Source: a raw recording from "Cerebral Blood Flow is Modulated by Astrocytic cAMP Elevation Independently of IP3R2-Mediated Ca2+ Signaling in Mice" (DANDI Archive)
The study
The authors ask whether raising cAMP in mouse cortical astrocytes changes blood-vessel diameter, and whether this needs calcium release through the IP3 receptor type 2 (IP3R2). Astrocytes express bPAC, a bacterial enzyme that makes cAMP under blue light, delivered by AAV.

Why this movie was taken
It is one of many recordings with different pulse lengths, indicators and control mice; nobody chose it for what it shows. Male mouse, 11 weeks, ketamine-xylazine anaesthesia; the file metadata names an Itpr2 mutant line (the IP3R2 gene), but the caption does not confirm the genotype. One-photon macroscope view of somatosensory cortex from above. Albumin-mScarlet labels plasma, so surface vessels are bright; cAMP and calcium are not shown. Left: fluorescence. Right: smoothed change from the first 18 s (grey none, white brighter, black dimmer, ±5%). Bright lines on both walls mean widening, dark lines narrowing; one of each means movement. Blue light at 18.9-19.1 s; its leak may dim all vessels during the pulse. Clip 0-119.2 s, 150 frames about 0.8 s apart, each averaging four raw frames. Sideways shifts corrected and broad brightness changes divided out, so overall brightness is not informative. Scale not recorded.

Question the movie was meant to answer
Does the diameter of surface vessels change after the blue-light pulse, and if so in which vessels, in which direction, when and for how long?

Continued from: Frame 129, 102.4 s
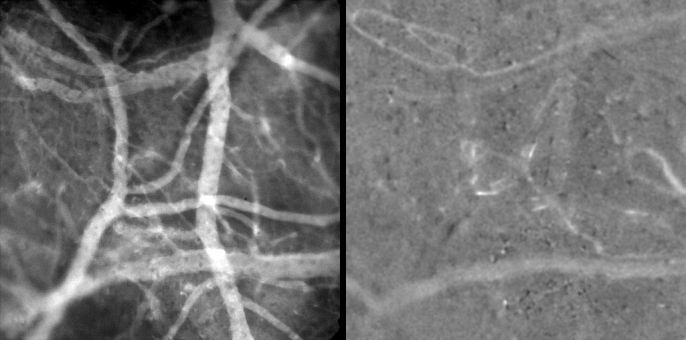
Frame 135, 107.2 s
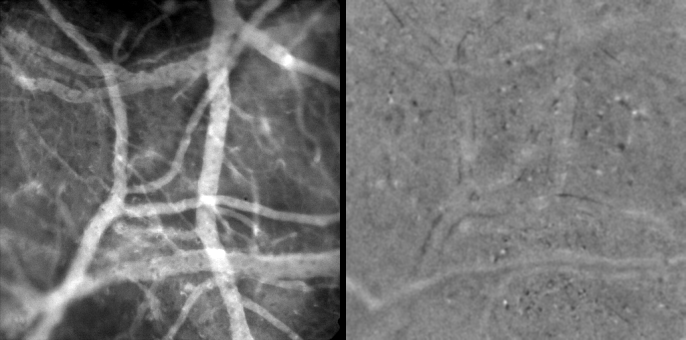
The arteries are probably beginning to constrict again, about 87-88 s after the pulse. The relaxed phase lasts through 104.8 s, with bright edges at the bend and lower part of the curved branch, then those edges fade. From about 105 s the left artery, curved branch, cross-link and upper branches lose width together, the left artery going from about 1.5% wider than average to 1% narrower by 107.2 s. The segment below the branch point shows dark lines first, from 105.6 s, only because it never regained its baseline width; it has barely changed. Lines on the left artery and the cross-link's upper wall are one-sided, so displacement may contribute. This renewed tone begins about 19 s after the previous re-constriction, strengthening the case for vasomotion; any bPAC effect might be to raise tone or enhance that rhythm.

Red-cell-rich blood enters the looping vessel at 103.2 s, fills it by 104.0 s and largely clears by 107.2 s. The lower vein's broad plasma-rich stream thins into layers, its upper one continuous with the re-brightened far-left tributary.

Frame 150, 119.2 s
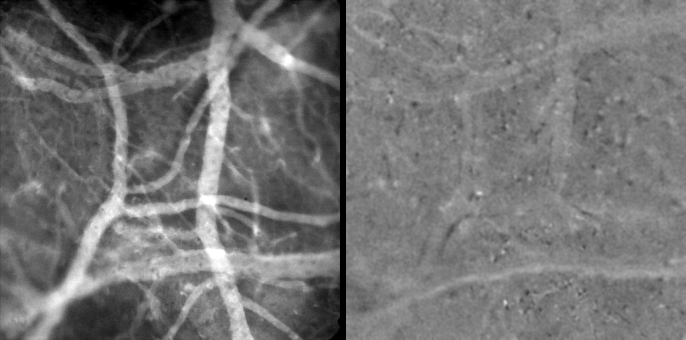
The arteries complete another constriction and release, which strengthens the case for vasomotion. Near 112 s the left artery, upper branches and curved branch are about 2.5% narrower than average and the cross-link about 1.5%. Then the curved branch and cross-link release around 116-117 s and are near their average width at 119.2 s, 100 s after the pulse. The left artery, its upper branches and the segment below the branch point release only partly and remain about 1.5% narrow. The large trunk changes by well under 1%, so narrowing there remains doubtful.

Releases near 82, 100 and 116-117 s suggest smooth muscle cycling about every 17-19 s, or 0.05-0.06 Hz, within the 0.04-0.13 Hz band used for arteriolar vasomotion in mice [PMC12096159]. The 18 s baseline covers barely one such cycle, so the extra width at 0 s and the slight narrowing just before the pulse were probably vasomotion too. bPAC may have raised tone during the longer narrowing, but that is unproven, and IP3R2's role cannot be judged here.

The lower vein switches from plasma-rich blood at 108.8 s to red-cell-rich at 111.2 s and back by 113.6 s, much faster than the arterial cycle.

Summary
Smooth muscle sets the calibre of pial arteries, while veins mostly carry whatever blood reaches them. Before the pulse at 18.9-19.1 s, the left artery, curved branch and cross-link had already gone from 1-2% wider than average at 0 s to about 1% narrower near 16 s. The cross-link and lower curved branch rebounded to about 1% wider at 22-24 s. From 26.4 s the arteries narrowed by 2-3%, most near 30 s; the curved branch and cross-link recovered by 34-36 s, but the left artery and its upper branches only partly. A longer narrowing built from about 41 s and was deepest at 73-80 s, at 3-5%. Smooth muscle released abruptly near 82 s, with some branches passing 2-4% beyond baseline, contracted again at about 87-98 s, released near 100 s, contracted at 106-114 s and released partly near 116-117 s. The large trunk changed by less than 1%. Throughout, the veins and the fine looping vessel carried alternating plasma-rich and red-cell-rich blood, before and after the pulse, without convincing wall changes.

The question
This movie answers partly. After the pulse, the left artery, its upper branches, the curved branch, the cross-link and the segment below the branch point narrow by 2-5%. A first narrowing starts about 7.5 s after the pulse and is partly reversed within 10 s; a longer one lasts from about 22 to 62 s after it, then breaks into cycles. The left artery is still about 1.5% narrow at 119.2 s. Widening is brief: about 1% at 22-24 s and 1-4% near 84 and 103 s. Veins show no convincing diameter change.

Whether bPAC caused this is unclear, because vasomotion preceded the pulse. In another mouse's recording, the astrocytic cAMP reporter peaks about 4-9 s after a 200 ms pulse and is back at baseline by about 37 s, so the deepest narrowing would come after the cAMP rise. Two other 200 ms bPAC recordings, one from this mouse, also end in a late narrowing of up to about 5-7%, at 65 and 87 s, while large vessels in one control stay within about 1%. The late phase is thus the better candidate for a response; the dip at 30 s is less consistent, since arteries in this mouse's other 200 ms recording were about 3% wider then. One recording of unconfirmed genotype cannot test IP3R2.

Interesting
1. A longer pulse gives the opposite sign. In this mouse and field, a 3 s pulse is followed by widening of the same arteries, by about 3-9% near 35 and 55 s, with only slight late narrowing. Larger cAMP rises may favour dilation, or the starting tone may differ. Confidence is high for the widening, low for the cause. Repeat both pulse lengths in random order with longer baselines.

2. Arterial releases near 82, 100 and 116-117 s suggest vasomotion of about 17-19 s, perhaps on raised tone. Confidence is moderate for cycling and low for a bPAC effect on it. Measure diameters through several minutes of baseline, with bPAC-free controls. The wide segment below the branch point joins each release at the same time but recovers under 2%, against 4-7% in the left artery and lower curved branch, so it stays narrow throughout.

3. Venous blood flows in layers: the lower vein's streams continue from particular tributaries, often downstream only, and alternate within seconds. This could reflect changing red-cell distribution upstream. Confidence is high for layering and moderate for haematocrit as the cause. Label red cells as well as plasma, and measure flux in tributaries alongside arterial diameter.

